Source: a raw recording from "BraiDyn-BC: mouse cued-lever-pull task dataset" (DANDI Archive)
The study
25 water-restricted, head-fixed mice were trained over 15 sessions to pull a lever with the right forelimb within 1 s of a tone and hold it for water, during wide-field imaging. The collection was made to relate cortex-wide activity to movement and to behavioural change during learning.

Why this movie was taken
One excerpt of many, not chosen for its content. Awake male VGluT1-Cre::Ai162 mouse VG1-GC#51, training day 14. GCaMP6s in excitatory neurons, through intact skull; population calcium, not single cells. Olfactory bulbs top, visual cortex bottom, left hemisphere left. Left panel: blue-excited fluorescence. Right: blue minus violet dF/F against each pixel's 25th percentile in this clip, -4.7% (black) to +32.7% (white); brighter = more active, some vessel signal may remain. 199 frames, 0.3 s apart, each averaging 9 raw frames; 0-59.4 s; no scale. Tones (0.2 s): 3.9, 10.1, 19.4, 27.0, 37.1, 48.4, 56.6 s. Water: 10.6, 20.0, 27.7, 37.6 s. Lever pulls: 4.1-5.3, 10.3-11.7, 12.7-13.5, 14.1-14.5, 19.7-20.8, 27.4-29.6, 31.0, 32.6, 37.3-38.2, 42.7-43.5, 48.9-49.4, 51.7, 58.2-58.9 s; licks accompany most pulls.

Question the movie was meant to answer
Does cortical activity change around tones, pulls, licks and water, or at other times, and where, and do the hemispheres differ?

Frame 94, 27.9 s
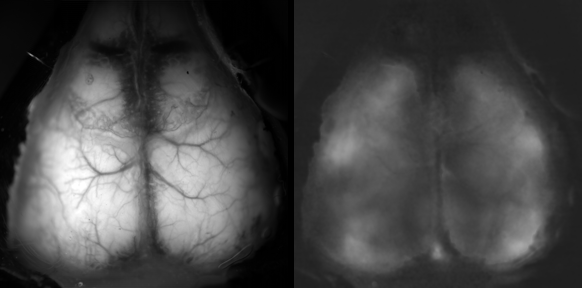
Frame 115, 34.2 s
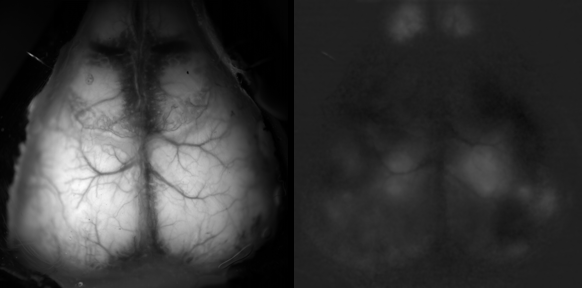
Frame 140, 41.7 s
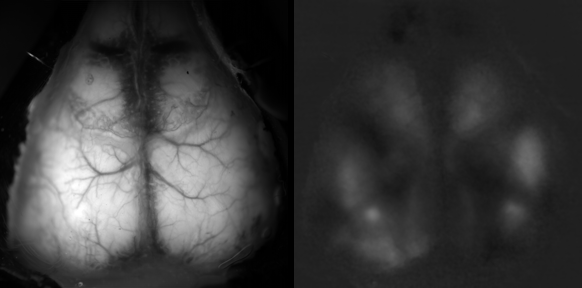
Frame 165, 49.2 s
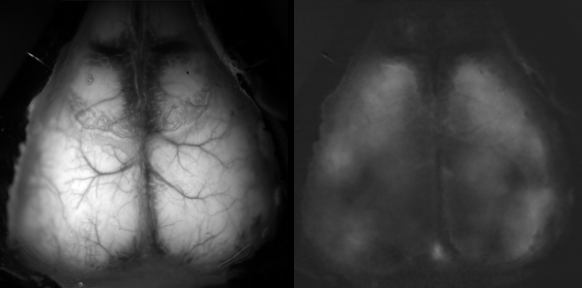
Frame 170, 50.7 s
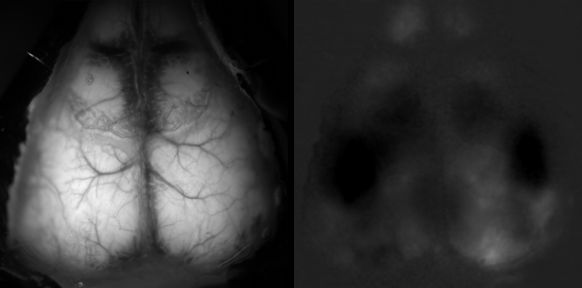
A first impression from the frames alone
Olfactory bulbs dip below rest during the quiet frontal-active state before pulls. The notes stress bulb rises after pulls, but there is a complementary low state. Both bulbs are below rest, the left more visibly, at 25.2-27.0, 37.2, 41.7-42.3 and 54.0-57.6 s, all moments when frontal motor cortex is raised and the mouse is between pulls. Conversely the bulbs are bright with frontal cortex low at 0.0, 15.0-15.3, 52.5 and 59.4 s. The opposition is not absolute, since both are active at 12.9, 28.8 and 32.1 s. Slow or held breathing while waiting would link them, since bulb activity is known to follow sniffing in other work; this is inference because respiration was not reported.

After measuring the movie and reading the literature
Smell centre is quiet before most lever pulls
In four mice working for water, the olfactory bulb signal was low just before 34 of 41 lever pulls and peaked after frontal cortex in 35 of 41; in two of the four mice the bulb was lower when frontal cortex was higher during waiting, but not clearly in the other two, nor in the first mouse at rest.

The tests that would decide the cause could not be run: no breathing record, no pupil for this session and no separate violet trace. Some tests also went against the claim. Bulb and frontal cortex are not opposed over the whole clip (r -0.08), frontal cortex is not raised at one of the five bulb troughs (24.9-27.3 s), and in one other mouse (#48) and in this mouse at rest there is no opposition (r +0.01, +0.27).

What is seen is a bulb signal, the same on both sides (r 0.98), that is low before most pulls and rises after them. Across five task movies from four mice it was below its median before 34 of 41 isolated pulls and peaked later than frontal cortex in 35 of 41. The dips are not made by motion, background or violet subtraction. 'Below rest' only means below the clip's own 25th percentile, and the stronger left dip is mostly damping of dim pixels.

In quiet frames, more than 1 s after any pull or lick, the two signals are opposed in the main movie (-0.59), the same mouse on day 7 (-0.60) and #109 (-0.72, 29 frames). That is two of four mice; #117 is weak (-0.26, p 0.07).

I think most of this is timing. After each bout frontal cortex drops within 2 s and rises again while the bulb is still decaying. A model using only pull and lick times predicts quiet-frame correlations of -0.72 to -0.78 in those three movies. Against this, removing the model leaves -0.33, -0.32 and -0.51, more than shifted data give, but -0.09 in #117 and +0.14 in #48. So timing is likely the larger part (about 65%), and a real link during waiting is possible but uncertain (17%). The opposition is also not specific to medial frontal cortex.

The driver is untested. Whole-bulb calcium rises with rapid sniffing even in clean air (PMC3610170), so slower sniffing while waiting is plausible; arousal and residual blood signal (PMC6893036) are not excluded.

The nearest paper is the source itself: it says MOs recovers quickly after the pull while the bulb follows pupil dilation, and by its caption Fig. 7 plots such traces. What is left as new is the counted pre-pull low and the waiting-period opposition in two of four mice. With 60 s per movie, the excerpt could have affected the strength of that opposition; averaging to 0.3 s could not have produced lags near 1 s.

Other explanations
1. Sniffing as the bulb's driver (faster around pulls and licks, slower while waiting). For: whole-bulb calcium rises with rapid sniffing even in clean air (PMC3610170). Against: UNTESTED here; no breathing record, 0.3 s frames. About 55%; compatible with the best explanation. Held breath specifically: 10%, no evidence.
2. Arousal/neuromodulation. For: source paper says bulb matched pupil dilation in one session. Against: no eye video in this session; UNTESTED. About 25%.
3. Residual blood flow or oxygenation. For: breathing and locomotion raise oxygenation in bulb and frontal cortex (PMC6893036); violet trace not available separately, so damping and removed blood signal cannot be told apart (bulb slope 0.33-0.85 of blue-only). Against: large blue rises and similar displayed traces in the brighter bulbs of #109 and #117. About 15-20%.
4. Real opposition beyond task timing (waiting state, or frontal suppression of bulb). For: residual r -0.32 to -0.51 in 3 of 5 task movies. Against: absent in #117 and #48, opposite at rest, zero-lag r near 0 in main, not frontal-specific. About 20%.
5. Motion, display or subtraction artefact producing the dips: under 3%; also seen in blue-only data.

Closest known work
NEAREST: PMC12307678 (source; opened). Same: slow pupil-like bulb signal after the pull, fast MOs recovery. Left as new: the counted pre-pull low (34 of 41 pulls) and the waiting-period opposition (2 of 4 mice).
PMC3610170 (opened). Same: whole-bulb mitral/tufted calcium rises with sniff bursts in awake head-restrained mice, even in clean air. Differs: no task, no cortex.
PMC6893036 (opened): locomotion and breathing change bulb and frontal oxygenation; oxygen, and together rather than opposed.
PMC7378796 (opened): bulb activity locks to sniffing without odour; no task or cortex.
PMC9298976 (opened): sniffing and motor cortex gamma rise together before locomotion in rats; positive, electrical, after brain stimulation.
PMC11209646, PMC5883328 (not opened; abstracts): arousal affects cortical areas differently.

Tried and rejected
Overall anticorrelation: rejected in main (r -0.08); significant only in #109, borderline in day 7 (p 0.05), positive in #48 (+0.52) and rest (+0.28).
Pure timing account: insufficient in 3 of 5 task movies.
Medial-frontal specificity and a true left-right difference: not supported.
Motion, background, violet subtraction: not the source.
Could processing make it? The 25th-percentile baseline is a constant, so it sets 'below rest' but not the correlations or order of peaks. Averaging 9 raw frames blurs to 0.3 s, far less than the 1 s lags, but hides sniffs. Excerpting matters: 60 s per movie, 3-11 usable pulls each, one rest clip; strength of opposition may be excerpt-dependent.
Cannot be run here: breathing, pupil, separate violet trace, whole session. Shift p values ignore the task's periodicity. Searches for sniff slowing or breath-holding before trained pulls found no direct report.

